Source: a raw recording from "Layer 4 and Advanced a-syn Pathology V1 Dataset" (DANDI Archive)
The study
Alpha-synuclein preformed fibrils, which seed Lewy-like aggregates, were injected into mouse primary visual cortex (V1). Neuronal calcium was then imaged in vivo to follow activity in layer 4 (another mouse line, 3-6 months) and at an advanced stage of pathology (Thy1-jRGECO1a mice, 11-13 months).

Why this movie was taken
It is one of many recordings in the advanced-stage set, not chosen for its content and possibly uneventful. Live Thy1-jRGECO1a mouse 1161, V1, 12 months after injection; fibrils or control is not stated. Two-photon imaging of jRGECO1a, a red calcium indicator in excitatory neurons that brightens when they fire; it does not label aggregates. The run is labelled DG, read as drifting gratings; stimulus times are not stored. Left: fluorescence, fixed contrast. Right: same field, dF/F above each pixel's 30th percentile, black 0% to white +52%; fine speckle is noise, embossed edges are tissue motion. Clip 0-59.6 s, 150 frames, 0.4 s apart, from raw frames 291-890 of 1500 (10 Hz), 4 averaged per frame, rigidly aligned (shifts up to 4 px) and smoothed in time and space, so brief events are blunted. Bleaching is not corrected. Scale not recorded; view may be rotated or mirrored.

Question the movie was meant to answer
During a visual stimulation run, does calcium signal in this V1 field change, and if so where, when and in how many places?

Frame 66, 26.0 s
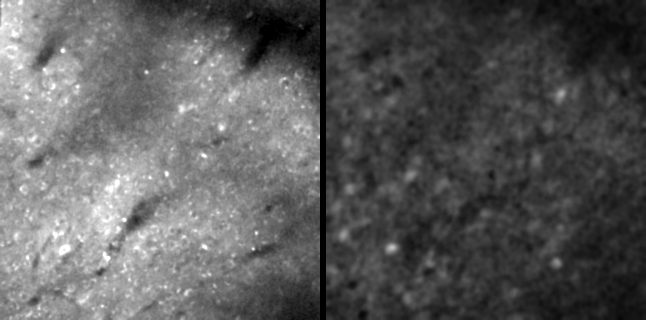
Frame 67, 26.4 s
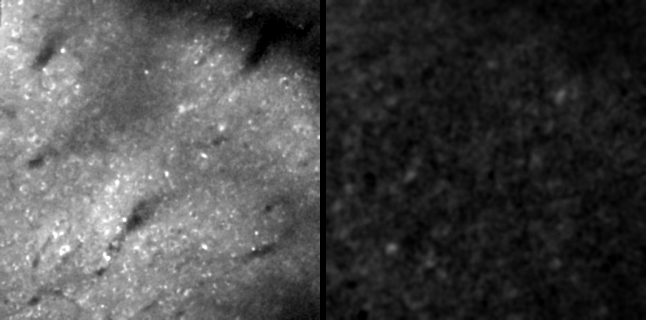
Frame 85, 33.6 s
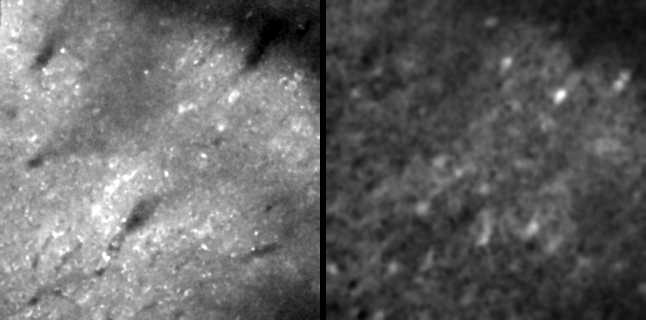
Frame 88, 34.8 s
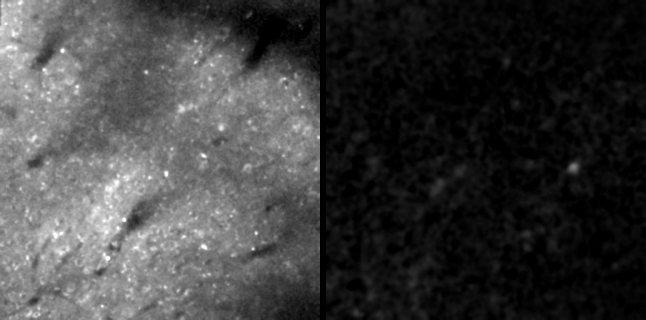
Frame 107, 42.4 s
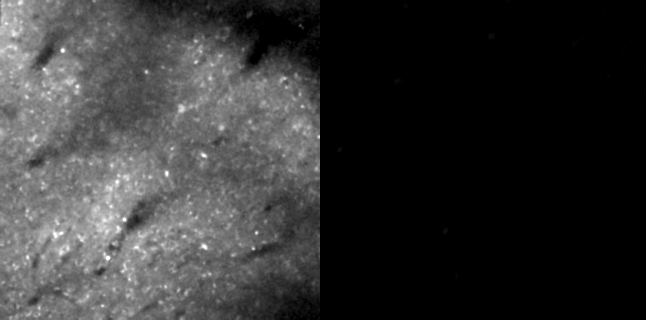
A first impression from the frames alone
A second site appears to be active selectively in the quiet phase. In the close-ups, a focus at apparently the same place is faint at 23.6, 35.6 and 56.0 s and clear at 59.6 s, each time over a nearly silent field. These times fall at nearly the same point of the 4 s cycle, close to or slightly after the border neuron's phase. The notes treated only the border neuron as out of step. A second site would suggest a small population driven in the opposite phase, such as cells responding to stimulus offset, and not one odd cell. Identity is judged by position in sampled frames, and the early appearances are weak, so this is tentative.

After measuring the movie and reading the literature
A few neurons fire between the network's volleys
Most of this patch of mouse visual cortex brightens together about every four seconds; four other neurons brighten in the gaps, whereas the cell picked out by the first reader is real but has only four events, too few to prove that it belongs with them.

What counts against the finding comes first. The named cell has four events in 60 s. It fails false-discovery control across 181 sites, its locking is no better than at places without a cell, where neuropil correction alone gave 5 opposite-phase hits in 300, and its uncorrected signal follows the volleys. Its one large event is the clip's last frame. Alignment to the stimulus, the decisive test, cannot be run because the times are not stored.

What is seen: the four appearances fall on one ring-shaped soma, and at 59.6 s the whole ring fills while its neighbours do not. Local shift is at most 0.2 px. All four events (3.6, 3.8, 3.5 and 10.4 sd) fall at phases 9 or 0 of a ten-frame cycle whose volley peaks at 3.5, none at volleys; 0 of 600 random places did this. Injected volley events of 7.5% were recovered in 7 of 13 cycles, so smaller ones may be hidden. The observation stands; "selectively active in the quiet phase" is about an even bet for this cell.

The wider idea, that the border neuron is not one odd cell, holds for a counted few. Four sites (35,315; 9,307; 90,219; 305,130) swing by more than 2% half a cycle from the volley; 0 of 300 interior and 2 of 300 edge non-cell places do, and three of the four peak in the trough without any correction. The border cell fires in 15 of 15 cycles. A second field of the same mouse has six such sites, four without correction. Of the other four movies, one has a single site and three none, two of these with few sites. This is therefore two fields of one mouse. Opposite cells are 4 of 32 locked sites, a minority and no more than uniform phases would give.

Processing: frame averaging and temporal smoothing blunt events but cannot move them half a cycle. The dF/F baseline lowers nothing selectively in troughs. Neuropil subtraction can create weak antiphase, which is why weak sites were dropped. The excerpt, 600 of 1500 raw frames, limits cycles and truncates the best event. Thick optical sampling mixes glow into the soma.

The likely reading is ordinary: a few V1 neurons respond to the other half of an external 4 s cycle (inference). Whether that is offset or onset, and any link to fibrils, is untested; treatment is not stated. ON- and OFF-preferring neighbours in mouse V1 are known (PMC9072422), leaving only this particular case as new.

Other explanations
1) For the named cell: sparse firing that happened to fall in troughs, where it is easiest to see and was chosen for that reason; 4 events, fails false-discovery control, locking no better than non-cell background; 0.4. 2) Neuropil correction making false antiphase: happens, 5 of 300 interior and 9 of 300 edge places at p<0.01, so weak sites such as (83,253; 0.9%) are not counted; excluded for 3 of 4 strong sites by uncorrected dF. For the named cell raw F itself bumps at frames 60, 91, 141, 150 while the annulus is flat or low; 0.1. 3) Volley-time activity of the named cell hidden by glow: small events possible (7 of 13 recovered); 0.2. 4) Motion or frame edge: two strong sites lie near the lower edge and edge strips give more false hits (18 of 300 against 5 of 300 at p<0.003), but phase-locked shift is <=0.15 px and 90,219 and 305,130 are interior; 0.05. 5) The minority are onset or direction-selective cells and the volley is the late or offset response: cannot be tested without stimulus times; 0.4. 6) Fibril pathology: treatment unknown; not testable.

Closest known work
Nearest: PMC9072422 (opened, keyword passages): mouse V1, cells sorted into ON (27%), OFF (55%) and mixed with bright/dark patches. Same: neighbouring cells with opposite preference. Differs: luminance patches, no 4 s cycle, no fibrils. What is left as new is only the particular case: 4 opposite-phase cells in a fibril-study mouse. PMC6181368 (opened, passages): Thy1-jRGECO1a V1 with gratings; selects only cells that increase during the stimulus; ON, OFF and ON-OFF types shown in retinal ganglion cells. PMC5519560 (opened, passages): strong, coherent neuropil response to gratings, like the field-wide glow here. PMC6971207, PMC7092962 (opened, passages): V1 grating responses, no matching offset result in what I read. PMC7237886 (opened, passages): grating plasticity, no match. PMC8643497 (opened, passages): cortical imaging after striatal seeding; no grating or offset passage. That some V1 neurons respond at stimulus offset or are suppressed by contrast is established knowledge; my searches retrieved no dedicated paper.

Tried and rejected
Matching rec_16238486 to the same field: no alignment (r=-0.06). Motion as cause: rejected. Uncorrected dF of the named cell: locks, if at all, to the volley (p=0.07, phase 3.2). Counting the 19 off-phase sites of rec_16238435: most lead the volley by about 1 s. (83,253): passes false-discovery control but amplitude 0.9% is at background, dropped. (261,85) and (259,247): 4 of 5 events in troughs, not strictly periodic, not counted. Excess over uniform phases: none; 4 of 32 locked sites are opposite, against 20% for uniform phases, so opposite cells are a minority, not an enrichment.

